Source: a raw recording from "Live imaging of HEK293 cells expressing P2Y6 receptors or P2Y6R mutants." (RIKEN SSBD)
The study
The authors study redox control of internalization of P2Y6, a Gq-coupled receptor. This series films live human HEK293 cells expressing single cysteine-to-serine P2Y6 mutants, one field per mutant, treated with UDP.

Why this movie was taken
It is the C52S recording (cysteine 52 to serine), inferred to test whether the mutant signals. The one fluorescence channel is inferred to be a cytosolic calcium dye, brighter with more calcium (probably Fura-2 at 340 nm, not a ratio); it does not show the receptor. Which cells carry the receptor is unknown. Left: fluorescence in grey, fixed contrast. Right: the same field as smoothed dF/F against frames 8-17: dark grey no change, red +25%, orange +50%, yellow +75%, white +100% or more, blue -35%, light blue -70%, dim areas black. 49 frames, 10 s apart, 0 to 8 min. UDP dose and timing are not recorded; addition is inferred at about 3 min (frames 18-19). Without bleaching or motion correction, dye fading also reads blue and movement or drift makes paired red and blue edges. No wild-type or empty-vector recording is available. Pixel size unknown.

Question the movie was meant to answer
Does fluorescence in cells expressing the C52S mutant change around the time of UDP treatment, and if so when, in which cells and for how long?

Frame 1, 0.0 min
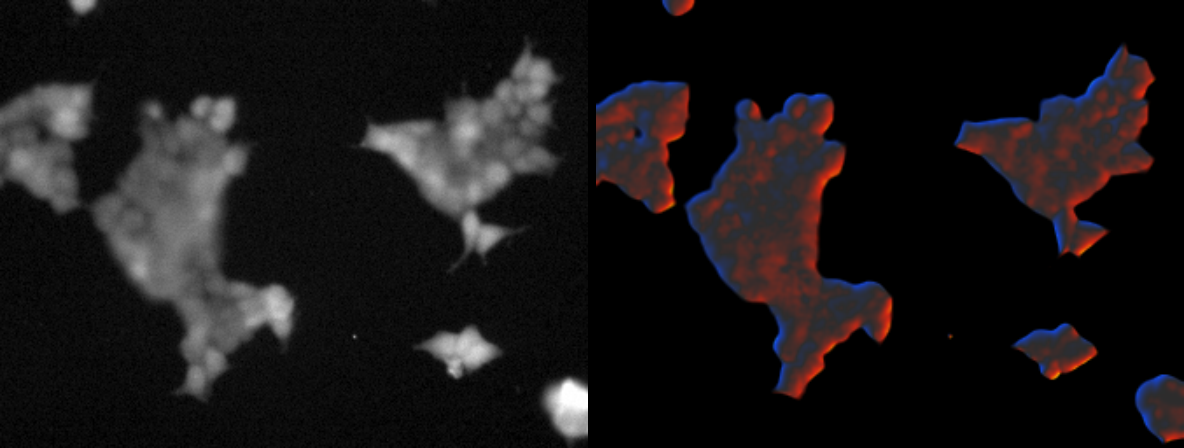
These HEK293 cells are at rest, with no UDP yet, so this frame shows their starting calcium level. They grow in cohesive islands with pointed processes at the margins, and some carry the P2Y6 C52S mutant. P2Y6 normally responds to UDP by activating Gq. Phospholipase Cβ then makes IP3, which opens calcium channels on the endoplasmic reticulum. Cytosolic calcium rises within seconds, store-operated entry can prolong it, and SERCA and plasma membrane pumps bring it back down.

The experiment asks whether a receptor lacking cysteine 52 can still run this chain. The presumed calcium dye reports only the far end, so it cannot tell lost coupling from a receptor that never reached the surface.

No cell stands out as firing. Rounded cells at island margins and the isolated cluster near the field's corner are brightest, probably because they are thicker or hold more dye, since single-wavelength intensity does not measure absolute calcium. Island interiors sit only slightly above the later reference, patchily, which fits dye fading or slight settling better than a calcium transient. Opposite gains and losses along facing island edges indicate drift. A real response should instead lift whole cell bodies.

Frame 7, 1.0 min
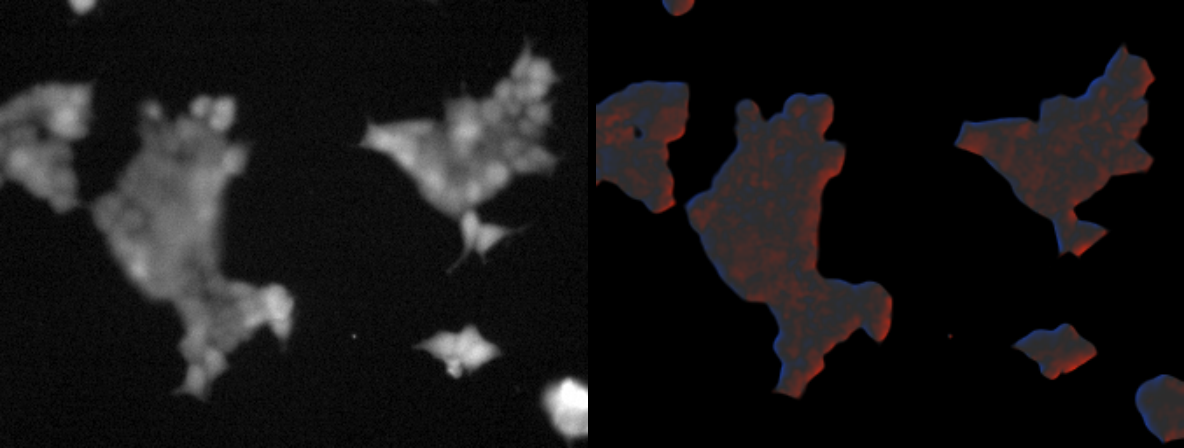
The HEK293 cells stay at rest through this minute: no cell body brightens and recovers strongly, as it would if IP3 were emptying stored calcium. Gq-driven transients usually last tens of seconds, so 10 s sampling should catch most large ones. Leak into the cytosol is presumably being balanced by SERCA and plasma membrane pumps. Any nucleotide the cells release themselves, or basal activity of the mutant receptor, is not driving large spikes.

The slight excess in the island interiors fades slowly and almost everywhere, without a wavefront. One exception is a diffuse patch low in the large island, which climbs from about 3% to 7% above rest by 0.7 min and is nearly gone by 1.0 min while the cells beside it only fade. A small spontaneous release is possible, but the rise is weak and has no clear cell outline. Elsewhere the trend supports dye fading or settling, although some convergence is built in because the reference period is approaching. The paired edges weaken together too, as expected if drift is carrying the islands toward their reference position. The quiet baseline says nothing yet about whether C52S can signal.

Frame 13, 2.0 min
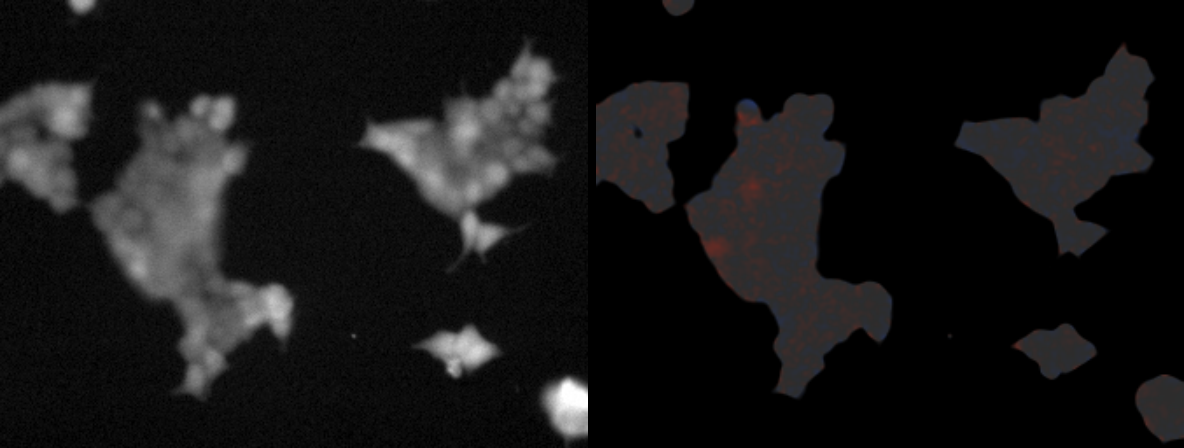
Two spots in the large HEK293 island probably have small spontaneous calcium rises, about a minute before the inferred UDP addition. A cell-sized patch at the island's flank appears faintly at 1.7 min, peaks at 1.8 min and is already fading at 2.0 min. A more diffuse patch in the interior appears at 1.8 min and also weakens. Neither has a paired loss beside it, so drift is a poor explanation. No front links them, so the cells seem to fire separately rather than pass on a wave.

Brief IP3-driven store release is plausible, perhaps triggered by nucleotides the cells release acting on endogenous purinergic receptors or the mutant, with SERCA and plasma membrane pumps then clearing the calcium. The rises reach only about 12% at the flank and 8% in the interior, slightly understated because they fall within the reference period. They show that these cells can produce local signals, and that isolated flickers after UDP will not prove C52S signalling.

The small knob cell at the island's upper margin shows paired gain and loss, which fits movement.

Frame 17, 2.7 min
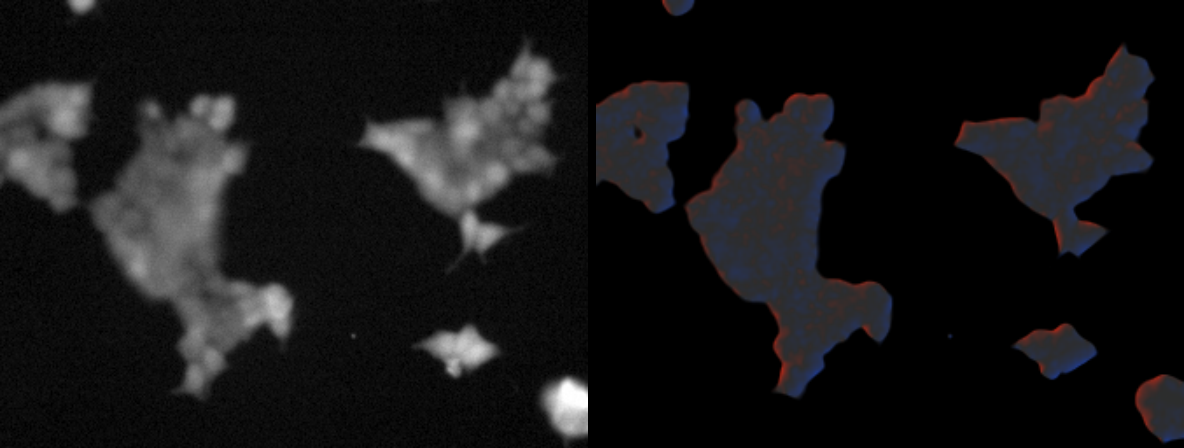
The HEK293 cells are back at resting calcium just before the inferred UDP addition. Both spots from the large island are gone by 2.2 min, so those rises lasted roughly 20-30 s. That suits a brief store release cleared by SERCA and plasma membrane pumps, and shows no sustained calcium entry.

Two weaker candidates follow. A group of cells at the upper corner of the neighbouring island brightens slightly at 2.2 min and fades over the next 20 s. A patch on the large island's lower flank, just below the earlier one, is clearest at 2.3 min. It could be a neighbouring cell firing, but it sits against a drifting edge, so this is uncertain. Neither spreads.

By 2.7 min all islands, including the isolated ones, gain along the same sides and lose along the opposite ones, as whole-field drift would produce. The faint interior loss fits dye fading better than falling calcium. C52S signalling remains untested.

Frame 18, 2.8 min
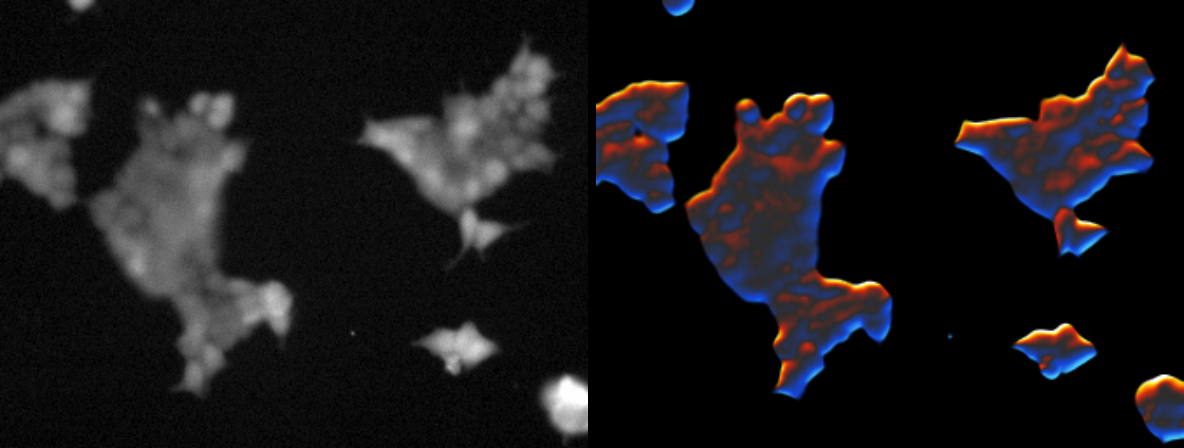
The HEK293 cells show no calcium response yet; instead the whole field has jumped abruptly between 2.7 and 2.8 min. Every island, including the isolated clusters, gains on its upper side and loses on the lower one, and even a cell-free speck moves the same way, so the cells are not crawling or contracting. The raw brightness of the cell bodies barely changes.

The patches inside islands pair a gain with a loss beside bright, rounded cells, as a shift would produce. With the shift allowed for, almost no cell area lies more than 10% above rest, and the broader gains in the lower part of the neighbouring island disappear, so no store release is hidden there.

The jolt may mark handling for UDP addition, slightly before the inferred 3 min; recordings of the C77S and C119S mutants show a smaller shift at the same point. Fluid shear can itself make cells release nucleotides, so an early rise would not by itself prove that C52S answers UDP. Whole-cell brightening without paired losses would be the stronger evidence.

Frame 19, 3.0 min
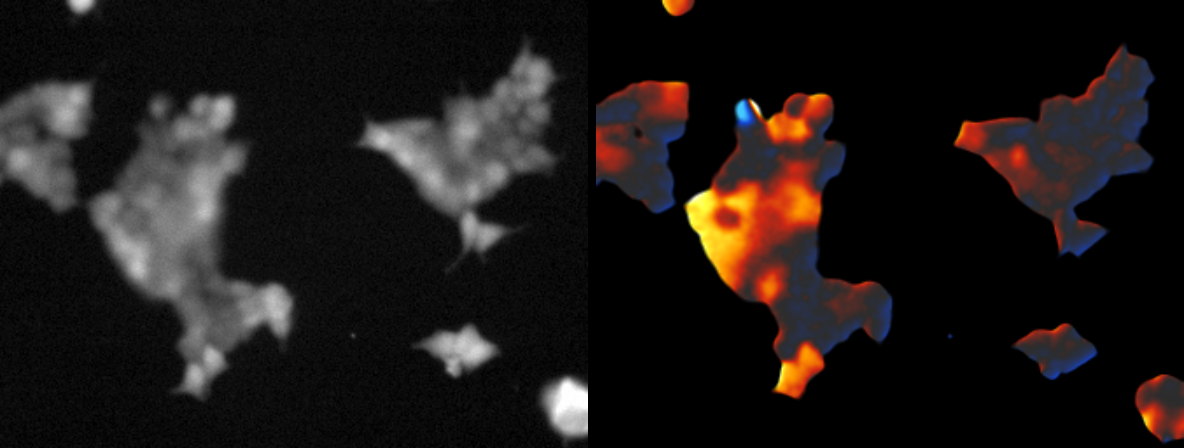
A subset of HEK293 cells now raises cytosolic calcium, within one 10 s interval and at about the inferred UDP addition. Along the large island's outer flank, whole cell bodies gain about 55-70%, most at the tip. An interior band reaching the opposite margin gains up to 45%, and cells at the upper margin and lower tail about 40-50%. These gains lack matching losses, and the field has almost returned to its earlier position.

Separate islands respond in the same interval: a cell at the field's upper border gains about 40%, and patches of both larger islands 15-27%. A bath-borne stimulus therefore fits better than a wave passed between neighbours, and the speed suits Gq-driven IP3 release of stored calcium. Much of the large island's lower half and the small isolated island stay at baseline, and one cell inside the active flank rises only about 15%, probably reflecting uneven receptor expression.

This is consistent with C52S still signalling. Recordings of four other mutants start in the same interval, one (C148S) without any jolt, so jolt-released nucleotides are a less likely cause. Endogenous receptors could contribute: wild-type HEK cells gave no significant calcium response to UDP up to 10 µM in one study, but one at 100 µM is reported (PMC13669135).

The knob cell at the upper margin abruptly widens, a shape change or movement rather than readable calcium.

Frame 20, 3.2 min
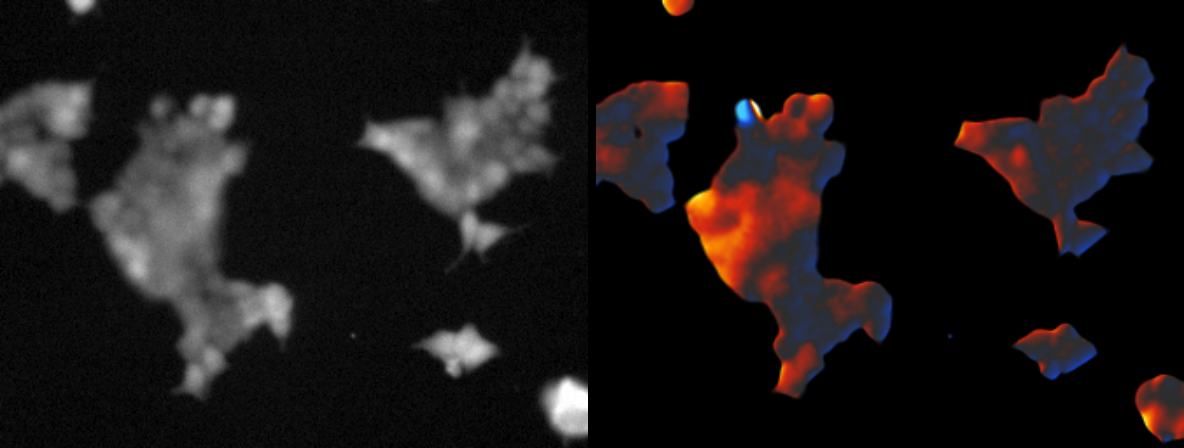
The responding HEK293 cells are already clearing calcium 10 s after the rise, and no clear new responders have joined. Cells at the large island's upper margin and lower tail, one near its lower flank and the band at the opposite margin fall from about 40-50% above baseline to 20% or less. The outer flank decays unevenly: the tip cell holds near 45% and the lower flank near 40%, while cells between them drop to about 25%, so each cell recovers at its own pace.

SERCA and plasma membrane pumps are probably outpacing release as IP3-receptor opening wanes or stores run down. Receptor desensitization is an unlikely cause within 10 s; earlier work reports that human P2Y6 desensitizes slowly (cited in PMC13669135). The fall therefore cannot separate C52S signalling from endogenous P2Y receptors.

The weaker responders in separate islands also decline: patches at 15-27% fall to about 6-20%, while the cell at the field's upper border stays near 36%. Allowing for drift leaves these gains in place, and they fall without matching losses, so they are probably small calcium transients that began together with those of the large island.

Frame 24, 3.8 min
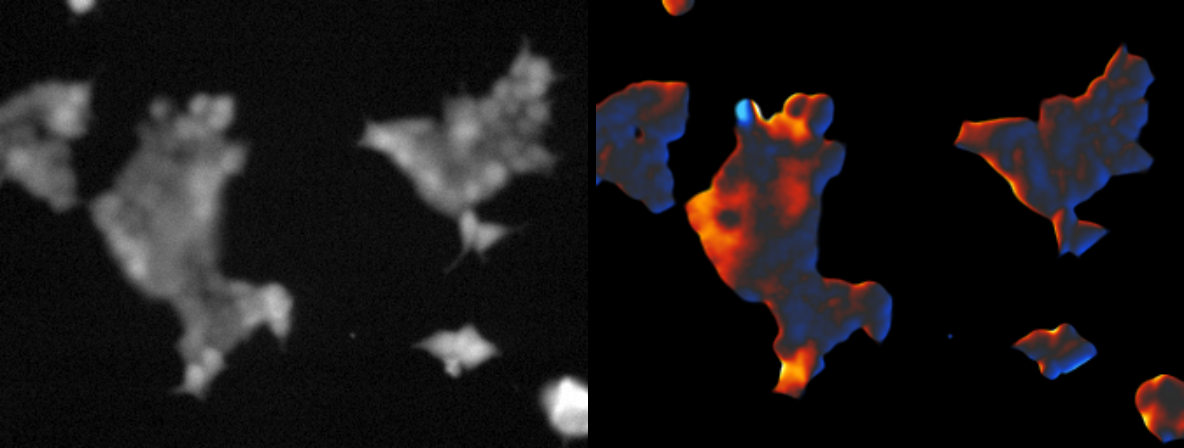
The responding HEK293 cells are not simply recovering: they keep raising and clearing calcium in repeated spikes. My 3.2 min reading of waning release now looks wrong, since that fall was probably a trough. At the large island's outer-flank tip, calcium rises to about 60% at 3.3 min, falls to about 46%, returns to about 60% at 3.7 min and is near 40% at 3.8 min; the flank cell below swings more widely, between about 55% and 25%. Cells at the upper margin and lower tail rise at 3.3 and 3.8 min but are near 0-15% at 3.7 min, so lamp flicker is unlikely.

Sustained IP3 with calcium feedback on its receptors, and SERCA refilling stores between spikes, would explain this. The drive therefore probably persists, which a single brief nucleotide puff explains less well. At 10 s sampling, true periods are uncertain.

One cell inside the active flank loses its small early gain and is at baseline by 3.8 min, so its neighbours' spikes do not recruit it. Most patches in separate islands have fallen to 10% or less without spiking, but the cell at the field's upper border still holds about 25-30%. This fits persistent C52S signalling, but endogenous P2Y receptors remain possible.

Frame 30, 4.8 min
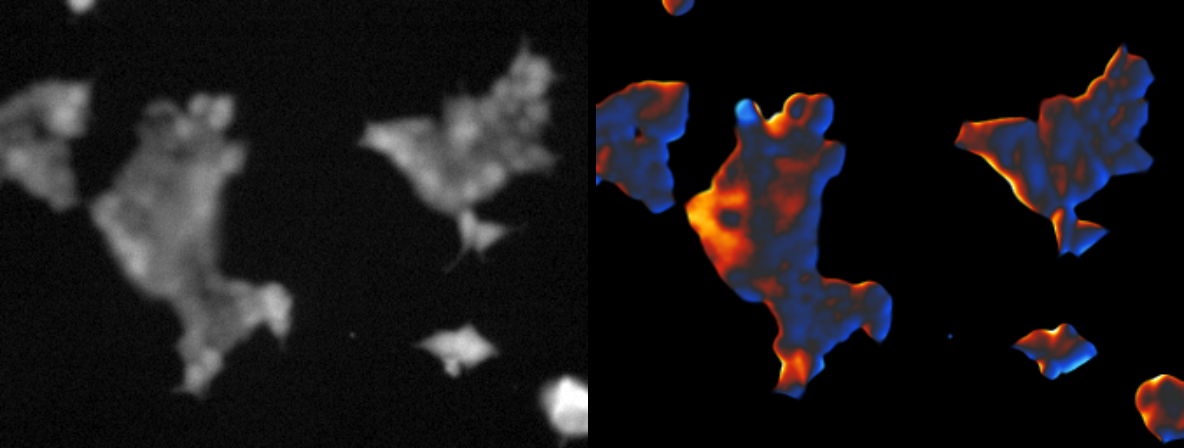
The responding HEK293 cells keep cytosolic calcium raised almost two minutes after onset, and they oscillate out of step with each other. The large island's outer-flank tip reaches about 50-60% at 4.0 min, then ripples between about 35% and 55% with shrinking swings. Store-operated entry probably supports this plateau, while IP3-receptor release and SERCA reuptake drive the ripples.

The flank cell just below the tip swings between about 30% and 46% in the opposite phase, high whenever the tip is low. A cell at the upper margin spikes to about 30% at 4.7 min from near baseline on either side, and the lower tail reaches about 47% at 4.2 min. Swings therefore shrink at the tip and in the fading band at the opposite margin, but not in every cell. Neighbours in opposite phase rule out lamp flicker. Alternation every frame sits at the sampling limit, so the true period is unknown.

At 4.3 min the knob cell at the upper margin opens from a compact body into a pale arc, perhaps blebbing or lifting; it cannot be read as calcium.

The unresponsive flank cell stays at baseline. In separate islands only the border cell, still near 20-25%, remains clearly raised. Persistence favours agonist still in the bath over a brief nucleotide puff, but does not identify C52S as the receptor.

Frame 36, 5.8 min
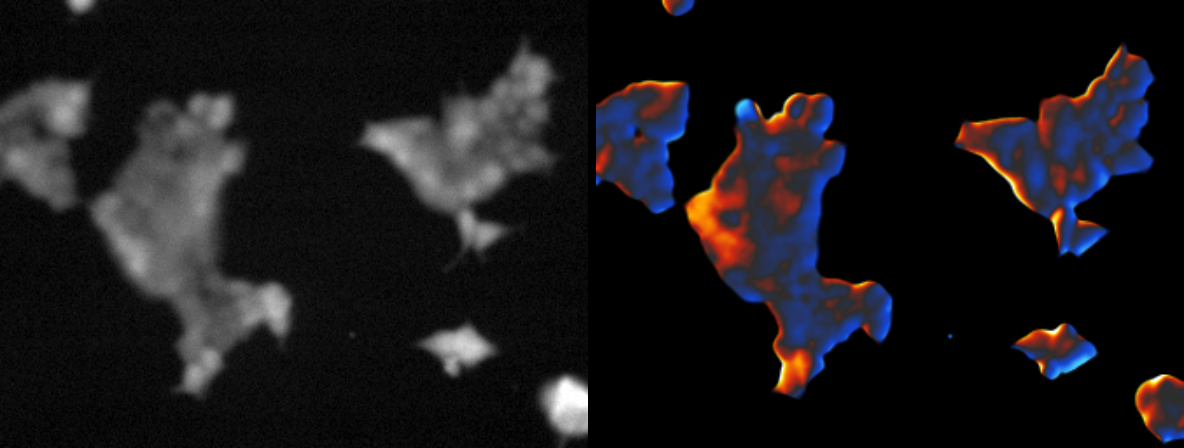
The large island's responding HEK293 cells still hold cytosolic calcium above rest almost three minutes after onset, with the plateau sagging only slightly. The outer-flank tip stays near 35-50%, and dye fading could account for part of its decline. Store-operated entry probably still balances the pumps, and the slow P2Y6 desensitization reported in other work would allow continued drive.

One cell just above the unresponsive flank cell keeps spiking: it reaches about 35% at 4.8, 5.2 and 5.5 min, returns almost to baseline at 5.0 and 5.3 min, and is intermediate at 5.8 min. Each spike is therefore cleared nearly completely before the next. Repeated IP3-receptor release and SERCA refilling would explain this, though a 20 s rhythm sits at the sampling limit. The lower tail is instead highest at 5.0 min, when this cell is at its trough, so the spikes are cell-specific. The flank cell below the tip swings less and settles near 30% by 5.8 min.

No clear new responders join, and separate islands show little beyond slow loss and drift, apart from the border cell's fading gain. Persistent C52S signalling remains plausible; endogenous receptors are not excluded.

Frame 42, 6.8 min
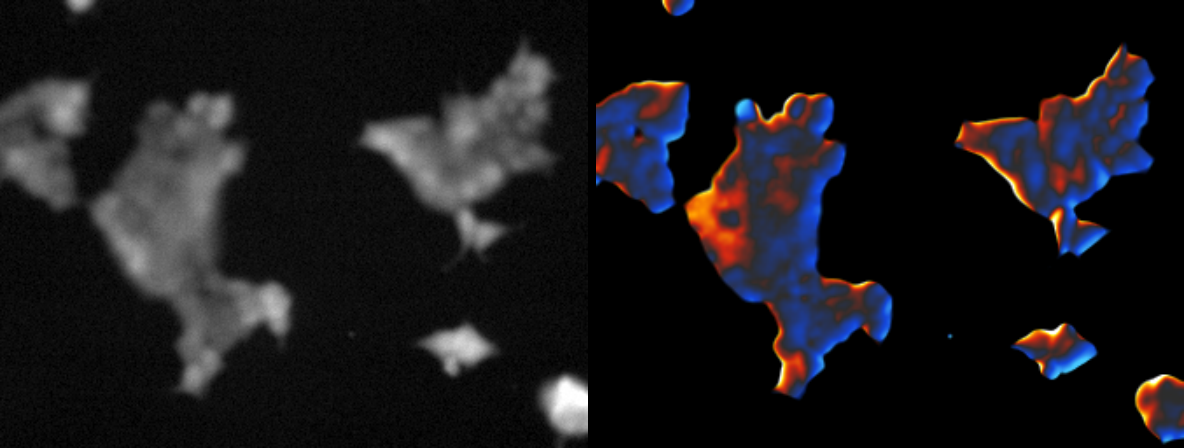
The large island's responding HEK293 cells still hold calcium above rest nearly four minutes after onset, but the response is slowly running down. The outer-flank tip stays near 30-45%, while the flank below it eases to about 25% and the lower tail falls from about 30% to 15-20%. Cells at the upper margin and in the band at the opposite margin are back near baseline. Store-operated entry probably still offsets much of the pumping at the flank. Weaker IP3 drive, partial desensitization or dye fading could each explain the sag.

The spiking cell above the unresponsive flank cell peaks at about 26% at 6.0 and 6.3 min, with a clear trough near 7% at 6.2 min, then varies less, between about 10% and 20% through 6.8 min. Its spikes are getting smaller, as expected if each release is weaker, although faster spikes could be missed at 10 s sampling.

The unresponsive cell remains at baseline despite raised neighbours, so calcium does not visibly spread into it. No clear new responders join, and separate islands only continue their slow loss. The long duration remains compatible with C52S signalling, without identifying the receptor.

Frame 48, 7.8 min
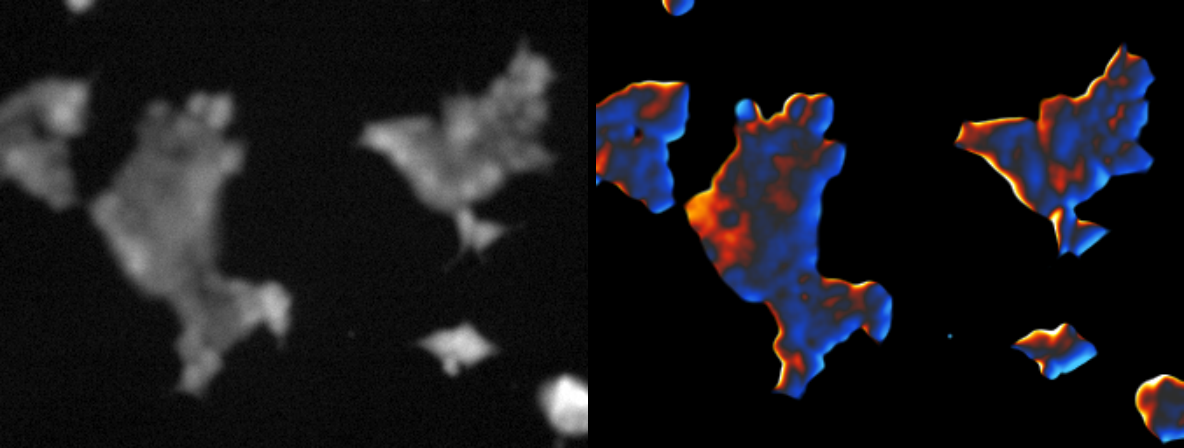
The large island's responding HEK293 cells still hold calcium above rest almost five minutes after onset, while the response keeps weakening and narrowing. The outer-flank tip stays near 25-40%, and the flank just below it falls from about 25% to 15-20%. Cells that never responded have lost roughly 5-10% to dye fading by now, so the true calcium gain is somewhat larger than these figures. Store-operated entry probably still offsets much of the pumping in these few cells.

The cell above the unresponsive one makes one last small rise, to about 16% at 7.3 min, and then reaches baseline by 7.7-7.8 min. Its oscillation has run down rather than settled onto a plateau, which supports weaker IP3 drive. The lower tail also returns to baseline. The unresponsive cell stays at baseline, and separate islands do not change.

The movie therefore shows a subset of cells responding from about 3.0 min, some until recording nearly ends. That is compatible with C52S signalling through Gq, but without empty-vector cells endogenous receptors remain possible, and without wild-type cells any loss of signalling strength cannot be judged.

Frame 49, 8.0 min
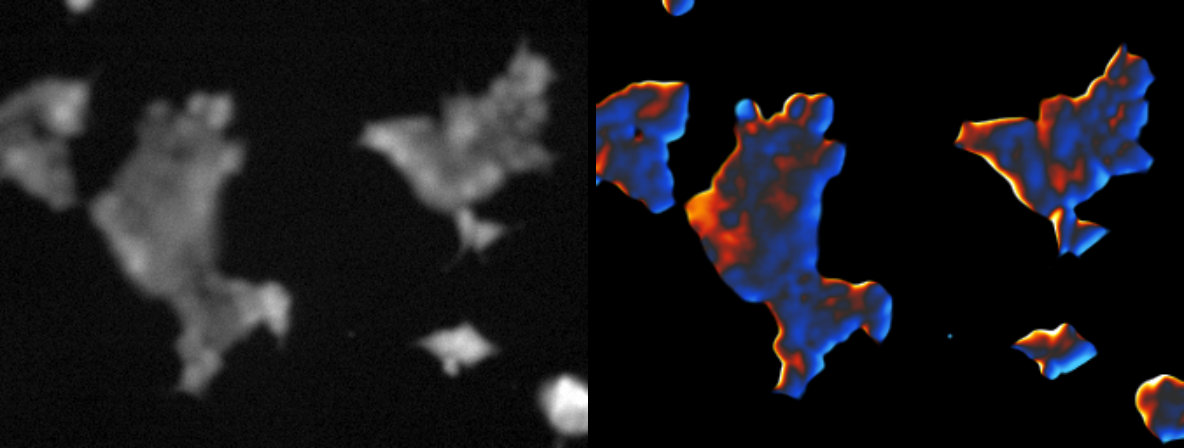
The responding HEK293 cells do not visibly change over this last 10 s. Calcium at the outer-flank tip still reads about 25-35% above rest and the flank below it about 15%, while the unresponsive cell among them remains slightly below baseline, as dye fading would leave it. Influx and store release therefore probably still nearly balance SERCA and plasma membrane pumping in these few cells, with no new spike. The movie ends before they recover, so the response lasts at least five minutes and its full duration is unknown.

The outer edge of the tip lies on the side where drift adds gain, so an apparent 50% there is overstated. With the drift allowed for, the tip and the flank cells farther inside both remain raised, which is the better evidence of persistent calcium, although a lasting change in cell thickness could contribute.

Fluorescence thus rises around UDP treatment most strongly in part of one island, oscillating early and then settling to a sagging plateau in a few flank cells; separate islands gain less and mostly fade within a minute. C52S may well signal, but this recording cannot assign the response to it.

